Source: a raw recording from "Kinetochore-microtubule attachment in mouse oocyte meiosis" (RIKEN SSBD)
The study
The authors ask how the stability of kinetochore-microtubule attachments is regulated in time and space during meiosis I in mouse oocytes, including the part played by Aurora B and C kinases.

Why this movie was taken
It is one of a set following Aurora B/C activity on chromosomes with a FRET sensor fused to histone H2B. The archive says 500 nM AZD1152, an Aurora kinase inhibitor, was added 1.5 h after nuclear envelope breakdown. The frame of addition is not recorded, and the set may include untreated controls, so whether this oocyte was treated is unsure. Left: confocal fluorescence, maximum projection of 5 planes 5 µm apart; green is the donor (shorter-wavelength) channel, magenta the acceptor (longer-wavelength) channel. They are scaled separately, so hue is not a calibrated FRET ratio. Right: transmitted light, middle plane. 47 frames, about 5.03 min apart, 0 to 231.3 min; field 30 µm. The stage at the first frame is not recorded. Whole-field jumps are probably microscope re-centring. Images are smoothed, contrast is fixed for this movie, and bleaching is uncorrected.

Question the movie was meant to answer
Does the sensor's signal on the chromosomes change over time in meiosis, and is it affected by the inhibitor if it was added?

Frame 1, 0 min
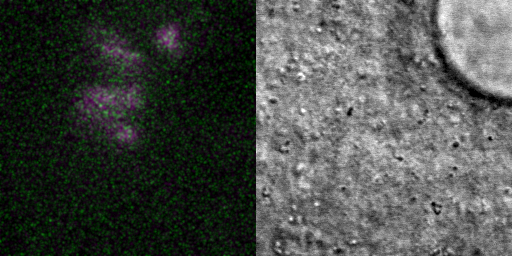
The chromosomes are in loose clusters in the cytoplasm of a mouse oocyte, probably early in prometaphase I, after nuclear envelope breakdown. The H2B-anchored sensor marks a broad mass, an elongated patch and a separate clump, spread over roughly 13 µm with no metaphase plate. Transmitted light shows granular cytoplasm around them and no nuclear boundary. The smooth, sharply rimmed sphere nearby lacks a nucleolus and the chromosomes lie outside it, so it is probably an oil droplet left by microinjection rather than the nucleus.

Mouse oocytes carry 20 bivalents, pairs of homologues joined by crossovers. Over several hours, spindle microtubules capture their kinetochores and align them. Aurora B and C phosphorylate kinetochore proteins and destabilise attachments, which allows errors to be corrected but must be restrained for correct attachments to persist. In the widely used version of this sensor, phosphorylation lowers FRET, so AZD1152 should raise acceptor emission relative to donor. H2B placement reports activity along chromatin rather than specifically at kinetochores.

Donor and acceptor both stand clearly above background on chromatin, the donor with a noisier background. With the channels scaled separately, this single frame gives no activity level, and cannot tell whether inhibitor is present.

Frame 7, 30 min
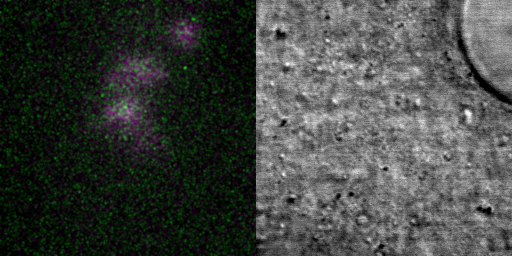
The oocyte is probably in prometaphase I, with its bivalents gathering into a band across a forming spindle. The focal depth switches between successive time points, so I compare like with like. At 5, 15 and 25 min, transmitted light passes through a smooth zone free of granules, as expected where spindle microtubules exclude organelles. Rod-like chromosomes lie in it roughly parallel to one another, suggesting that microtubules are pulling homologous kinetochores apart along a common axis. Between 5 and 25 min the chromatin becomes a more continuous column, lying across the rods, and a clump off to one side at 5 min is no longer separate from 15 min on. This fits congression, although outliers remain at one end of the column.

The 0 and 30 min views lie largely outside this zone, so my first note underestimated the chromosome spread, about 20 µm at 25 min. Donor and acceptor brighten together when focus is better, but the donor gains more: acceptor relative to donor is about 10% lower in the spindle views. Depth alone can therefore imitate a small FRET change, and nothing here shows changed Aurora activity or inhibitor action.

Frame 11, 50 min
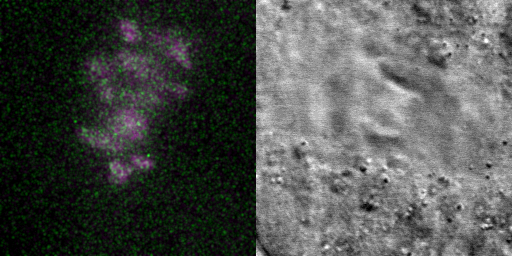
The bivalents remain in prometaphase I: most lie within the spindle, but they have not settled into a tight plate. At 35 and 45 min, many appear as stacked rods lying across the chromosome band, consistent with homologous kinetochores being pulled toward opposite poles. By 50 min the rods in focus are fewer and more unevenly tilted, and chromatin still spans roughly 14 by 20 µm with gaps between groups. A clump stays off to one side from 35 to 45 min, and chromatin still lies there at 50 min, so my earlier congression reading was too strong.

Repeated release and recapture of microtubules could keep bivalents moving, as in other mouse oocytes at this stage, but rotation or a focus change could also make the band look broader. Small ring-like bodies at one end at 45 and 50 min may be bivalents with two crossovers.

Donor and acceptor both stay faint, with no sustained relative shift that would indicate Aurora inhibition.

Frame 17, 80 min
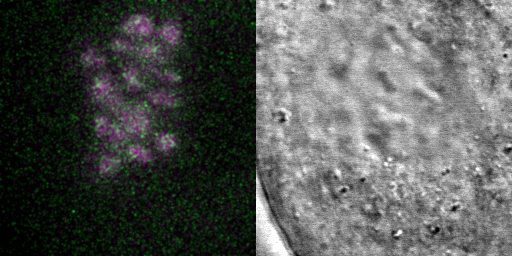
The bivalents remain in prometaphase I: they are more individually resolved and still rearranging rather than locking into a metaphase plate. From 55 min the sensor-marked chromatin separates into compact bodies, and by 65 to 70 min many lie around the edge of the group with a sparser middle. This resembles the ring-shaped prometaphase belt known from other mouse oocytes, seen obliquely. By 75 to 80 min bodies again occupy the middle, so the ring may partly reflect viewing angle.

The overall spread barely changes, about 12 by 19 µm at 80 min, but neighbouring bodies shift by micrometres, as expected if kinetochores keep changing their microtubule contacts. Tilted, often parallel rods persist in the granule-free spindle zone, so some bivalents are probably under tension. The oocyte margin comes closer to the chromosomes by 80 min, but a focus change or rotation could explain this as well as spindle movement.

Donor and acceptor sharpen together, with no sustained relative shift to indicate Aurora B/C inhibition.

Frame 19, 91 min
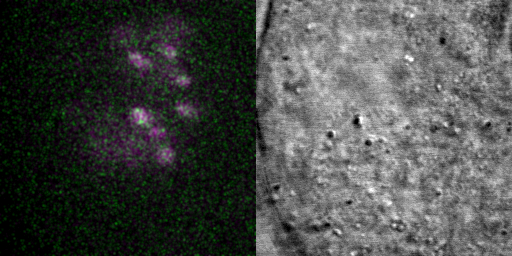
The bivalents are still in prometaphase I, spread through the spindle with no compact metaphase plate. At 85 min the sensor-marked bodies form several groups over about 14 by 18 µm, with one separate at the edge. The rods in the granule-free spindle zone lie more nearly parallel than at 80 min. This suggests that several bivalents share a pulling axis, probably because their homologous kinetochores are attached toward opposite poles, although rotation or a small focus change could also align them in view.

The apparent loss of chromosomes at 91 min is most likely a depth change: granular cytoplasm replaces the spindle rods, and only about seven bodies stay distinct over blurred chromatin. Some are elongated along the same slant as the rods at 85 min, so the shared orientation may extend to another depth. The oocyte margin stays nearby, but this focus jump rules out measuring spindle migration.

Both channels weaken at 91 min, the donor slightly more, so acceptor relative to donor rises by about 10%. The off-spindle views at 0 to 30 min favoured the acceptor in the same way, so this is probably an effect of depth and not a fall in Aurora activity.

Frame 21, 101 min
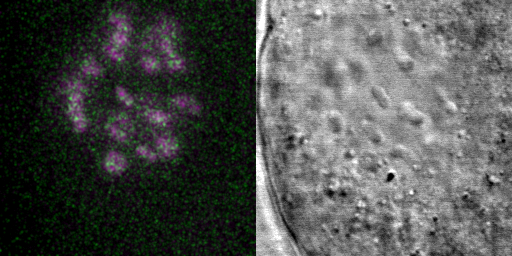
The bivalents remain in prometaphase I, still scattered through the spindle without a plate. The organelle-poor spindle zone and its rods are back in view at 101 min, after granular cytoplasm at 91 and 96 min, confirming that the apparent loss of chromosomes came from a change of depth.

At least three sensor-marked bodies coincide with slanted, nearly parallel rods about 2 to 3 µm long. Their slant matches that of the elongated bodies at 91 min, supporting a pulling axis shared across depths, probably through homologous kinetochores attached toward opposite poles. Chromatin nevertheless spans about 17 by 19 µm, including about 15 µm along that axis, so orientation has outpaced congression. A string of bivalents curves along the side facing the oocyte margin, blurred in transmitted light and so probably at another depth; part of the scatter may therefore reflect an obliquely viewed belt.

Donor and acceptor recover with focus, but acceptor relative to donor settles only part of the way back, about 5% above its level at 80 to 85 min. A view at a new depth could do this, so it is not yet evidence of lower Aurora B/C activity.

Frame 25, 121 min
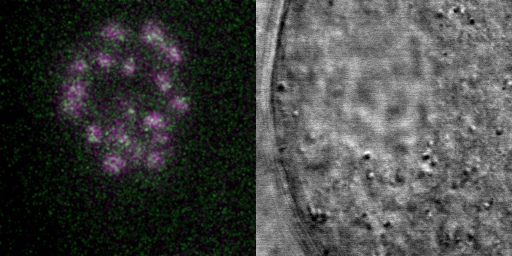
The bivalents probably remain in prometaphase I, arranging themselves around the spindle rather than forming a compact plate. From 106 min a chromosome-poor middle takes shape, and by 116 to 121 min sensor-marked bodies nearly encircle it, while a central rod-shaped bivalent ends up nearer the lower arc. The ring spans about 15 by 18 µm and persists through several frames, strengthening the oblique-belt idea. In other mouse oocytes, chromosomes congress along the spindle surface to the rim of the future equator, forming such a belt, and are later stretched toward opposite poles (PMC12457643).

Rods remain tilted in view through 116 min, so some bivalents are probably under tension. The rounder bodies at 121 min could be bivalents seen nearer end-on, so spindle rotation may also have opened the ring; transmitted light has shifted depth and cannot settle this.

If nuclear envelope breakdown preceded 0 min, any scheduled AZD1152 addition has passed. Acceptor relative to donor has stayed about 6 to 7% above its level at 35 to 85 min, the direction expected of less phosphorylation. But the rise began with the focus jump at 91 min and is no larger than the earlier effect of depth, so it cannot be credited to the inhibitor.

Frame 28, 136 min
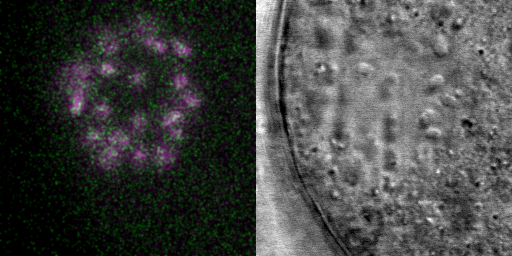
The bivalents hold their belt around the spindle, in what is probably late prometaphase I, and still show no compact plate. Transmitted light now supports the belt directly: by 131 to 136 min, rounded bodies matching sensor-marked bivalents line the far edge of the organelle-poor zone, where it meets granular cytoplasm. They therefore sit at the spindle's periphery, and the chromosome-poor middle is probably spindle interior viewed partly along its axis. Their rounded outlines, unlike the earlier rods, fit that end-on view, although depth also changed.

The ring remains about 16 by 18 µm, and most bivalents keep their order around it, even as two or three stay inside. Such quiet rearrangement over 15 min suggests the belt is more settled than the looser group at 80 min; more persistent kinetochore attachments could explain this, but microtubules are unlabelled.

Donor and acceptor show no clear relative shift, so altered Aurora B/C activity is not evident.

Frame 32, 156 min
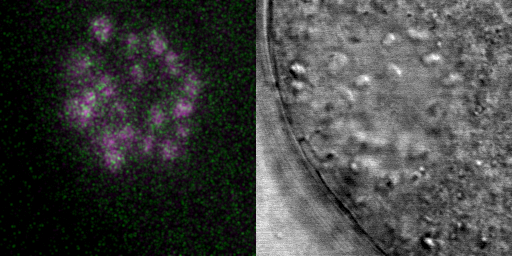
The bivalents keep their belt around the spindle, still probably in late prometaphase I. At 141 min about 18 of the 20 are separable, and the group stays near 16 by 18 µm. Bivalents at the top of the ring drift sideways, those beside the oocyte margin move down and those opposite move up, largely keeping their order. That suggests a turn of the whole belt rather than individual release and recapture. The margin's slope changes in the same sense, so the oocyte itself may have rotated.

Transmitted light from 146 min resolves inner bivalents at the same depth as some on the rim, while others across the ring stay blurred. The belt is therefore probably tilted, and my claim of a purely peripheral arrangement was too simple: some bivalents may lie within the spindle. Their differing tilts show no single pulling axis in view.

Donor and acceptor show no sustained relative shift, so Aurora B/C inhibition is not evident.

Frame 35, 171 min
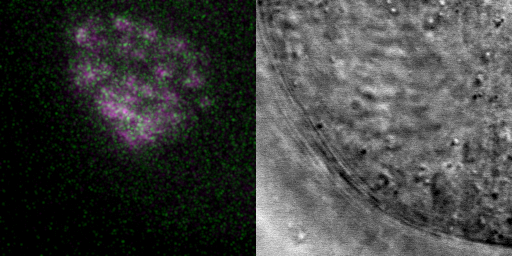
The bivalents keep their belt until 166 min, then appear to close up on its margin-facing side, probably because the spindle is tilting late in prometaphase I or metaphase I. Through 161 and 166 min, the large bivalent at one end, the inner one near it and those on the far arc keep their relative places, while groups nearest the oocyte margin begin to merge. By 171 min these form a dense band roughly parallel to the margin, and the chromosome-poor middle has filled in.

The rods in the organelle-poor zone, blurred at 171 min, now lie nearly parallel in a stack, unlike the mixed tilts at 156 min. Together these changes fit a belt seen more from its side, with homologous kinetochores pulled along a shared axis. True congression into the spindle's middle could contribute. Several bivalents still project outside the band, but a tilted plate would also look broad, so this view cannot say how well they are aligned along the spindle. The chromosomes come no closer to the margin, so spindle migration is not evident.

Acceptor relative to donor slips by about 5% between 166 and 171 min, as the view changes, which is within the effect of depth. One acceptor-rich bivalent at 161 min does not establish altered Aurora B/C activity.

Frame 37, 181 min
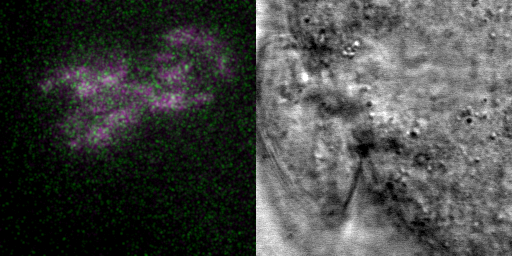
The oocyte has entered anaphase I and is now extruding its first polar body. At 176 min the sensor-marked bivalents draw into elongated streaks, and a cleft opens between a margin-facing group and an inner arc. By 181 min the cell surface cuts inward as a cleavage furrow, pinching off a lobe roughly 12 µm wide. The oocyte has thus probably activated APC/C and separase, which cut the cohesin holding homologues together.

Chromatin now spans about 22 µm, on both sides of the neck and still continuous through it. This suggests lagging or still-joined homologues, although projection could overlap separate ones. The crowding at 171 min may therefore have been anaphase beginning, rather than the spindle tilt I proposed.

No compact plate was seen before division, but the belt was viewed partly along the spindle axis until 166 min, which hides how tightly bivalents were aligned along it. An ordinary metaphase could have passed in that view, so the missing plate is weak evidence for weakened checkpoint control or AZD1152. Donor and acceptor show no clear relative shift.

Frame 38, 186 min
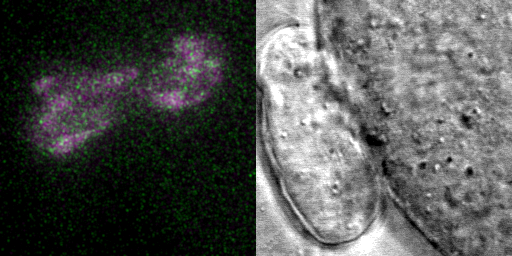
The oocyte continues anaphase I and first polar body extrusion, with its two chromosome sets now largely apart. At 181 min chromatin ran continuously between them; by 186 min only a dim gap remains there. Total spread stays near 22 µm, so the gap probably comes from trailing chromatin joining its sets more than from the sets moving farther apart. This weakens my suggestion of still-joined homologues and favours brief lagging or overlap in projection.

The outer set opens into a V whose arms trail back toward the oocyte, as expected when kinetochores lead and chromosome arms drag. The polar body is clearly outlined, roughly 14 by 25 µm, though a depth change exaggerates its sudden appearance. Its border remains blurred between clefts on either side, and the upper trailing arm appears to overlie the oocyte, so abscission is not established.

Donor and acceptor show no clear relative shift, leaving Aurora B/C activity unresolved.

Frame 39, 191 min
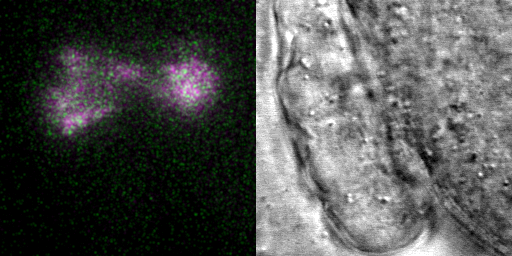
The oocyte is probably passing from late anaphase I into telophase: the chromosomes it keeps have gathered while the polar body set still trails. The inner set, an open arc about 9 µm across at 186 min, is now a dense round mass of roughly 6.5 µm. Chromosomes converging at their spindle pole could explain this, though a more end-on view or focus change could contribute.

The outer set keeps its V, but its upper arm now includes a separate clump near the border between polar body and oocyte. Faint signal reaches from there toward the inner mass, so a lagging chromosome or thin bridge remains possible, as does blur. Total spread is about 21 µm, so the sets have not visibly moved farther apart.

The border now looks more continuous, but the focal depth differs, so abscission is still unproven, and the polar body's newly irregular outer edge may be cortical folding or simply another depth. The inner mass brightens in both donor and acceptor, as packing or focus would cause, giving no clear Aurora B/C readout.

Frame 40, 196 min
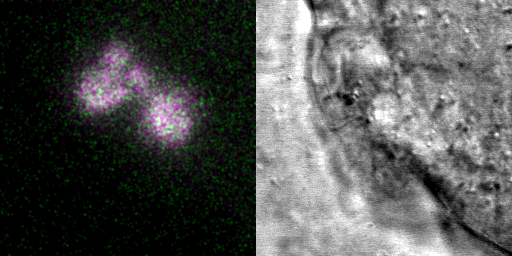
The oocyte is probably in telophase I, with both chromosome sets now compacting and coming closer together. The outer set has closed its open V into a dense mass, with one lobe above it and a clump facing the oocyte, while the inner set stays a round mass of about 6 µm. The outer set lies in a wrinkled lobe in transmitted light, and the inner set lies just inside the oocyte margin, so each probably still belongs to its own compartment.

Total spread falls from about 21 to 14 µm, the centres of the sets draw from roughly 12 to 14 µm apart to about 7.5 µm, and the line joining them tilts relative to the margin. The division axis may have turned partly out of view, which could also exaggerate compaction. The polar body could instead be starting to retract: its outline has gone from a smooth lobe to a wrinkled one, although the focal depth differs. The clump persists between the sets with faint signal toward the inner one, so a lagging chromosome or thin bridge remains possible and abscission unproven.

Donor and acceptor change together, giving no clear Aurora B/C shift.

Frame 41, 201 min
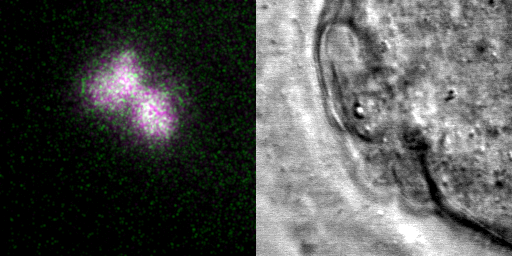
The two chromosome sets now appear to touch, so the oocyte is either in telophase I with its division axis turning out of view or is failing to complete cytokinesis. The centres of the sets lie about 5 µm apart, down from about 7.5 µm at 196 min, and the clump between them has merged with the outer set. The projection would bring the sets together if they now overlap in depth, and the changed surface outline fits such a turn.

A retracting polar body could also draw them together. The lobe outlined over the outer set is now only about 8 by 14 µm. Near the inner set the oocyte's dark margin ends in a knot, and the granular cytoplasm beyond it shows no clear boundary toward that lobe. Mouse oocytes with blocked Aurora B/C begin to extrude polar bodies and then retract them, as reported for a dominant-negative Aurora C and likened to the effect of AZD1152 (PMC3937256). Focus alone could still hide the boundary, and retraction would not by itself identify a drug.

Folds and a rounded lobe outside the margin, with little H2B signal, suggest a pliable polar body cortex. Donor and acceptor show no clear shift.

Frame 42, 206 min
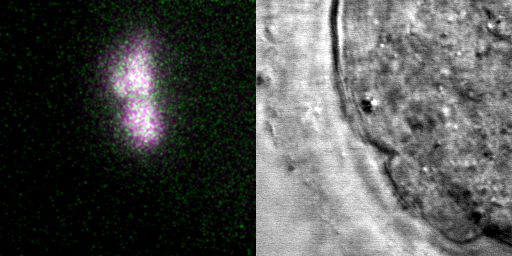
The two chromosome sets have stopped converging in this view and remain separate masses, probably in telophase I, while the axis joining them turns. Their centres stay about 5 µm apart, as at 201 min, but the axis swings by roughly 40° in 5 min until it lies almost parallel to the nearby cell margin. A narrow dim cleft separates them, so the sets have not fused, and last frame's contact was probably partly overlap in projection.

Whether cytokinesis is succeeding remains unclear. In transmitted light, both sets lie over granular cytoplasm just inside the margin, with no visible boundary between them. A notch and a rounded lobe, with little H2B signal, lie below. A collapsing polar body could look like this, but so could one turned to lie above or below the oocyte, since the middle plane may miss its border.

Donor and acceptor keep their balance, giving no Aurora B/C readout.

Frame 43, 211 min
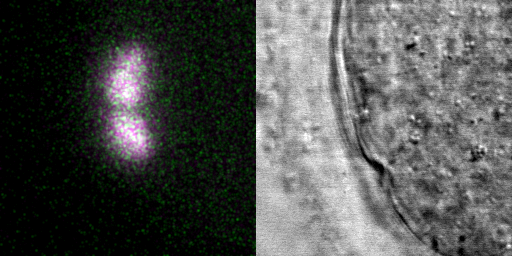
The two chromosome sets are staying apart in probable telophase I, and the turn of their axis has nearly stopped. Their centres are about 5 to 6 µm apart, slightly more than at 206 min, and the dim cleft between them has deepened. The convergence up to 201 min has therefore not continued. That weakens the idea of the sets still being drawn together, but a failed cytokinesis could also leave two separate sets in one cytoplasm.

The surface notch and the nearer, lower set shift together by about 2 µm, so the oocyte or the field probably moved as a whole. The lobe below the notch has flattened into a nearly smooth margin, either because its cortex relaxed or because the middle plane now cuts another depth. Granular cytoplasm still runs past both sets with no visible boundary between them, leaving abscission unproven.

Donor and acceptor remain balanced within noise on both sets, so there is no clear change in Aurora B/C activity.

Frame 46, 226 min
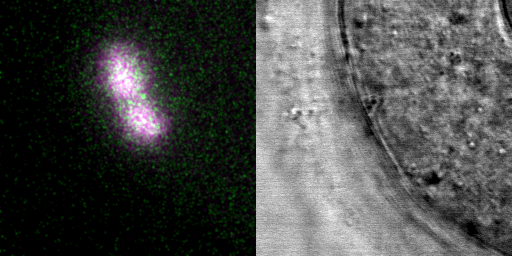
The two chromosome sets remain compact and separate, probably at the end of telophase I, while the axis joining them turns back the other way. The dim cleft fills in at 216 and 221 min, when the centres seem only about 4 µm apart, but returns as a narrow waist by 226 min with the centres again about 5 µm apart. That suggests temporary overlap or blur rather than the sets fusing. The axis swings back by about 20° from its direction at 211 min and follows the local slope of the oocyte margin, as it would if the oocyte rocked as a whole.

The surface notch is gone by 216 min, leaving a smooth margin with both sets about 3 µm inside it. This could be the smoothed cortex of a failed division, or a polar body now lying above or below the middle plane, so cytokinesis remains unresolved. Neither set visibly expands into a nucleus; mouse oocytes normally keep chromosomes condensed into meiosis II, though no second-division plate is identifiable.

Donor and acceptor show no sustained relative shift, so altered Aurora B/C activity is still not evident.

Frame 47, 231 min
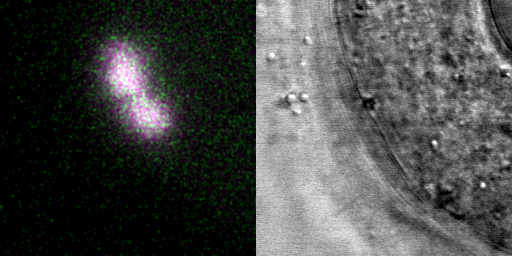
The oocyte ends the recording with two compact, separate chromosome sets, and little has changed in five minutes. Their centres stay about 5 µm apart, the narrow waist between them persists, and their axis turns by less than 10°, still following the oocyte margin. Holding apart for 30 min after the apparent approach argues against continuing collapse, and neither set visibly swells into a nucleus or forms a second-division plate.

A dark body on the margin, visible as small granules at 226 min, lies beside the waist. It could be a remnant of the furrow, but also a granule or debris. Granular cytoplasm runs past both sets without a visible boundary, so the oocyte either failed cytokinesis, its polar body having been drawn back in, or holds its polar body outside the middle plane.

Donor and acceptor again stay balanced. Across the movie, acceptor relative to donor rose by only about 6 to 7% after 91 min, with a change of depth, and had drifted back by 171 min. Aurora B/C inhibition is therefore neither shown nor excluded without a calibrated ratio.

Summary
In meiosis I, spindle microtubules pull homologous kinetochores toward opposite poles while Aurora B/C destabilises faulty attachments. Cleavage of arm cohesin then lets homologues part, and an off-centre division ejects one set in a polar body.

This oocyte began with loosely clustered chromosomes, probably in prometaphase I. From about 5 min, rod-like bivalents lay in an organelle-poor spindle zone, often sharing an axis (101 min), yet stayed scattered. From 106 to 166 min they formed a belt about 16 by 18 µm, probably seen obliquely. Chromatin crowded toward the oocyte margin at 171 min, perhaps by spindle tilt or the start of anaphase.

Homologues were separating by 176 min, and a furrow marked off a polar body at 181 min, with chromatin spanning about 22 µm. Both sets then compacted, and their centres came from about 13 µm to about 5 µm apart between 191 and 201 min, as the polar body outline wrinkled and shrank. They stayed separate masses to 231 min, when no polar body was visible in the middle plane. Cytokinesis therefore either failed or lay out of view.

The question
Not clearly answered, but no large change occurred. Sensor brightness on chromatin rose as the chromosomes came into focus and packed together. After background subtraction, acceptor relative to donor was about 1.2 (display units) in the early spindle views, 1.3 at 101 to 121 min, and 1.2 again from 171 min to the end. The late masses are thus no richer in donor than early chromatin seen at comparable focus.

The mid-movie rise of 6 to 7% has the direction expected of AZD1152. But it began with a focus jump at 91 min, and depth alone moved the balance by about as much at 0 to 30 min. It also faded without any sign of washout. One sibling oocyte (L10) shows what a large response looks like: its balance rose by about 80% in the first hour as donor fell by nearly 40%, and its chromosomes later stretched across the division unaligned. That could be loss of Aurora activity, though its treatment is unlabelled too. Two others (L5, L6) varied within about 10%, like this one. This oocyte was therefore untreated, or had responded before the recording began, or responded too weakly to see. Raw ratios, the addition time and labelled controls would decide.

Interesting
1. After separating, the sets approached and the polar body outline shrank from about 14 by 25 µm and disappeared. Retraction would explain this, and mouse oocytes with blocked Aurora B/C extrude and then retract polar bodies (PMC3937256); rotation out of view could look similar. Confidence in failure is moderate to low, and failure alone would not prove a drug effect. Test: follow membrane, midzone microtubules and chromosomes in full volumes, with and without AZD1152, then count chromosomes in each cell.

2. The oocyte entered anaphase at about 176 min without a plate being seen. A weakened checkpoint could allow this, but the belt was viewed partly along the spindle axis, so an adequate plate could have been missed; confidence that none formed is low. Test: image kinetochores, Mad2 and securin in 3D, with and without AZD1152.

3. Bivalents in the belt turned together by about 15° between 136 and 156 min while largely keeping their order. The spindle or whole oocyte may have turned as a unit, with fairly persistent attachments; confidence is moderate. Test: track kinetochores against labelled spindle poles and cortex, and assay cold-stable microtubules.

